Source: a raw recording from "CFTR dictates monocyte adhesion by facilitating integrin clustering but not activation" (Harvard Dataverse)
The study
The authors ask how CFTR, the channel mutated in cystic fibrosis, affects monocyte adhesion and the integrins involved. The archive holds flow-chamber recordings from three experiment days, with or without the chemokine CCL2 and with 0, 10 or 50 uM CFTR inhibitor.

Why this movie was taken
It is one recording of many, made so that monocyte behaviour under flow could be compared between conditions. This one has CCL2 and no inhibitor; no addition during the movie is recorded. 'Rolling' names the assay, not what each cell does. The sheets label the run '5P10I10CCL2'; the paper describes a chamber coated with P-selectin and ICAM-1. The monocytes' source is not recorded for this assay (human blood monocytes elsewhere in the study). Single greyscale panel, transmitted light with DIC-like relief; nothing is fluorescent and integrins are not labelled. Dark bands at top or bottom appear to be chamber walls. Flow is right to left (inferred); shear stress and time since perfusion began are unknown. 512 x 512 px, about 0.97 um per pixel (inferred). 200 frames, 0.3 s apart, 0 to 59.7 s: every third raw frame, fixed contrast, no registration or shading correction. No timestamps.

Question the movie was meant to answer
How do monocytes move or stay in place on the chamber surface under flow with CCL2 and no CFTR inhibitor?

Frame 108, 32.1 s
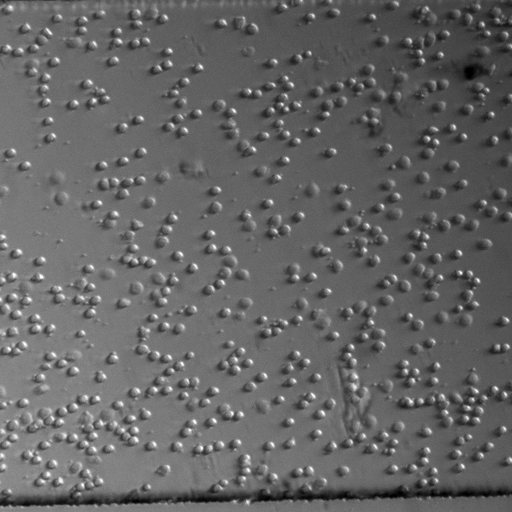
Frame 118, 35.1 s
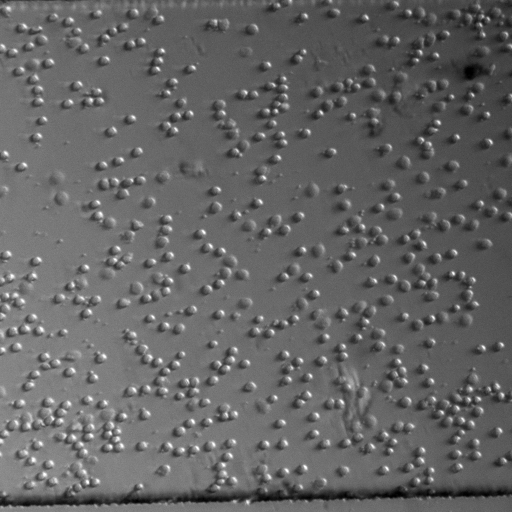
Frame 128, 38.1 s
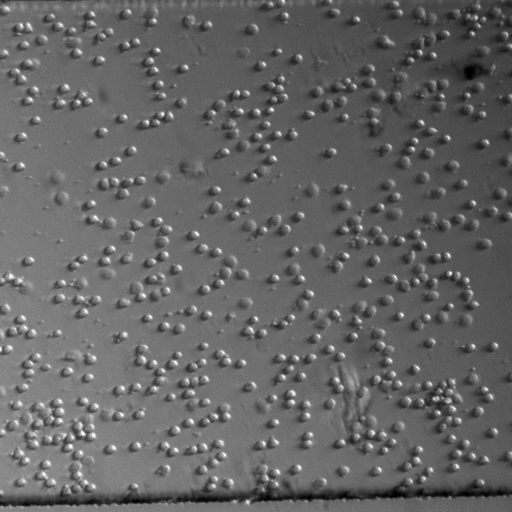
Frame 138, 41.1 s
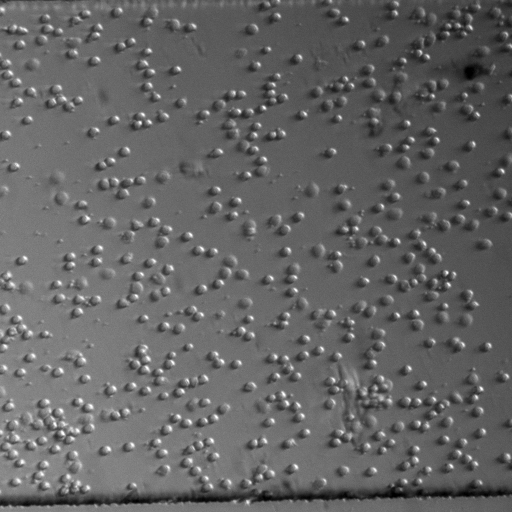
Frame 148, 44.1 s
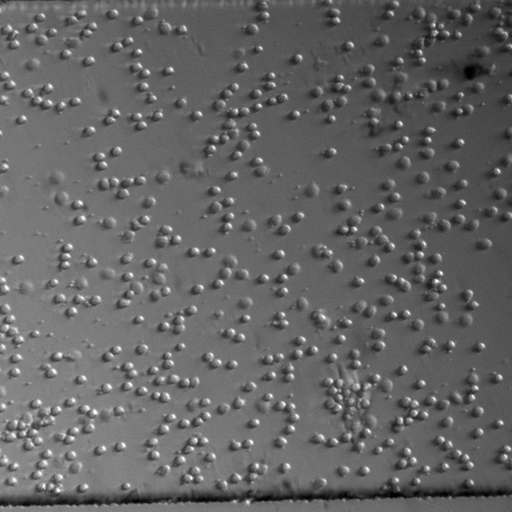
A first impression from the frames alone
Monocyte clumps jam, burst free, run faster than single rollers and jam again. Seen: about ten cells pack upstream of the elongated object and stay there for several seconds. They jump about 25 µm by 39.6 s, nearly pause, jump again after 40.5 s, lodge at 41.7-44.1 s, then leak away cell by cell. The dense cluster and the mid-field rosettes repeat smaller versions of this cycle. Rolling models usually treat each cell as independent. Inference: slow cells act as brakes, packed cells share load, and one failure overloads the rest, as in a traffic jam or avalanche. If so, crowding changes both mean speed and apparent adhesion, which would confound comparisons between CCL2 and inhibitor conditions. Freely carried aggregates being caught from above remain an alternative.

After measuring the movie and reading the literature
Touching monocytes make sudden slips more often
In six of six recordings from one day, rolling monocytes that touched several others made sudden forward slips about 1.4 to 2.4 times as often as lone ones nearby, but in the movie in question they were not faster on average and nothing here shows a traffic-jam-like cause.

First, what went against the idea. In this movie, clumped monocytes are not faster on average than single rollers (0.72 vs 0.70 px/frame); their median is lower and they stand still more often. Release of paused cells rises with contact number, but false neighbours give the same rise. Joint release of touching cells, 0.029, lies inside the image-level null of 0.013-0.045, although it exceeds a weaker null. The test an avalanche needs, the order of release at full frame rate, could not be run.

What is seen is one clump going through stop, run and stop. Slow rollers converge, a blurred cell or aggregate arrives at frame 120, and the inner cells leave while larger outer ones stay. The group pauses at frames 128-131, moves about 25 px by frame 133, runs again at 136-139 and lodges on the elongated object. Its members change throughout.

What is counted is slips. Compared with single cells in the same place and ten seconds, cells in groups of five or more slip 1.4 times as often here (1.03-2.02) and 1.7-2.4 times in five of five other movies. When independent fields were summed as images, two real contacts gave more slips than two false ones in five of five composites, none of which included other2. The support has limits: slips are rare, the within-cell median does not change here, two movies lose the within-cell effect at a stricter cut, and groups of 2-4 show no excess after a slow step in one movie. Joint release exceeds the image-level null in three of four movies tested, not in this one.

The cause is untested. I favour ordinary stop-and-go rolling modified by brief sticking, stacking and collisions (about 45%), over selection or local flow, carried aggregates, or an avalanche (about 15-17% each). Collision alone does not fit: in other4 cells shift together with no collider in view, and the aggregate event in other3 can be read either way.

Keeping every third frame can merge steps and make successive releases look simultaneous. All movies come from one day and the pattern occurs with and without CCL2 and inhibitor, so it says nothing about CFTR. That neighbour number may affect scores is an inference.

The source paper could not be opened. The nearest opened paper shows forward jumps of rolling neutrophils on P-selectin when a tether breaks; what remains is the link with touching neighbours, which older papers that I could not reach may already report.

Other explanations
1. Jam/avalanche. FOR: stop-run-stop kymograph; more stationary steps in groups here; joint release above the image-level null in 3 of 4 movies; joint shifts without a visible collider. AGAINST: release rate against contacts is an artefact; joint release here is within the image-level null; outer slow cells stay; 0 strict groups of >=3 here. Order of release, varied density and varied shear are untested. About 15%.
2. Flow-carried aggregates moving as units. FOR: blurred arrival at frame 120; a large aggregate appears in one frame in other3, though whether it hit the paused cells or includes them cannot be told. AGAINST: slow rollers converge first. About 15% as whole cause.
3. Selection or local hydrodynamics: mobile cells meet more neighbours. FOR: the excess shrinks when only movers are kept; within-cell median difference is nil here, and two movies lose the effect at the stricter cut. AGAINST: slip ratio survives place and time matching in 6 of 6. About 17%.
4. Tracking artefact behind the slip result. Image null argues against, but it omits other2 and jumps over 12 px, the mover filter (>15 px net) can admit tracks because they slipped, and slips were not hand-checked. About 8%.

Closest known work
Nearest opened: PMC4928115 (passages), neutrophils rolling on P-selectin jump forward when one load-bearing tether breaks. Same: stop-and-go slips on P-selectin. Different: no count against touching neighbours appears in the passages read. What is left as new: the association between contact number and slip rate.
PMC5663538 (passages): mentions secondary capture of flowing cells by adherent leukocytes; no clump slips in the passages read.
PMC13685610 (passages): actin cortex and integrin clustering; no clump motion in the passages read.
PMC2824748, PMC1839892 (not opened; abstracts): simulations of leukocyte rolling.
From memory, unverified: King and Hammer on interacting rolling leukocytes (about 2001) and leukocyte strings; searched for and not found. These could already contain the finding.

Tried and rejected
Needed and not run: full-rate (10/s) tracking for order of release; varied density or shear; height or bond imaging; image null for other2; co-release image null for other6; hand check of slips; rosettes one by one. These need other data or calls I no longer had.
Rejected: patch-matching from frame 124, which locked onto static cells; all-detection speeds, inflated by immobile singles; tracked co-slip, where phantom pairs gave 0.075-0.108 overall and 0.226-0.253 for cells ahead, against 0.094 overall in this movie; position-level superposition, which omits image overlap; release rate against contacts, an artefact.
Could sampling produce it? Every third raw frame is kept, so several small steps can merge into one jump and successive releases can look simultaneous: this could produce joint release and jump size, less readily a difference between grouped and single cells sampled alike. Transmitted light flattens layers, which can hide cells and break tracks; the image null addresses this only partly. No duplicate frames.

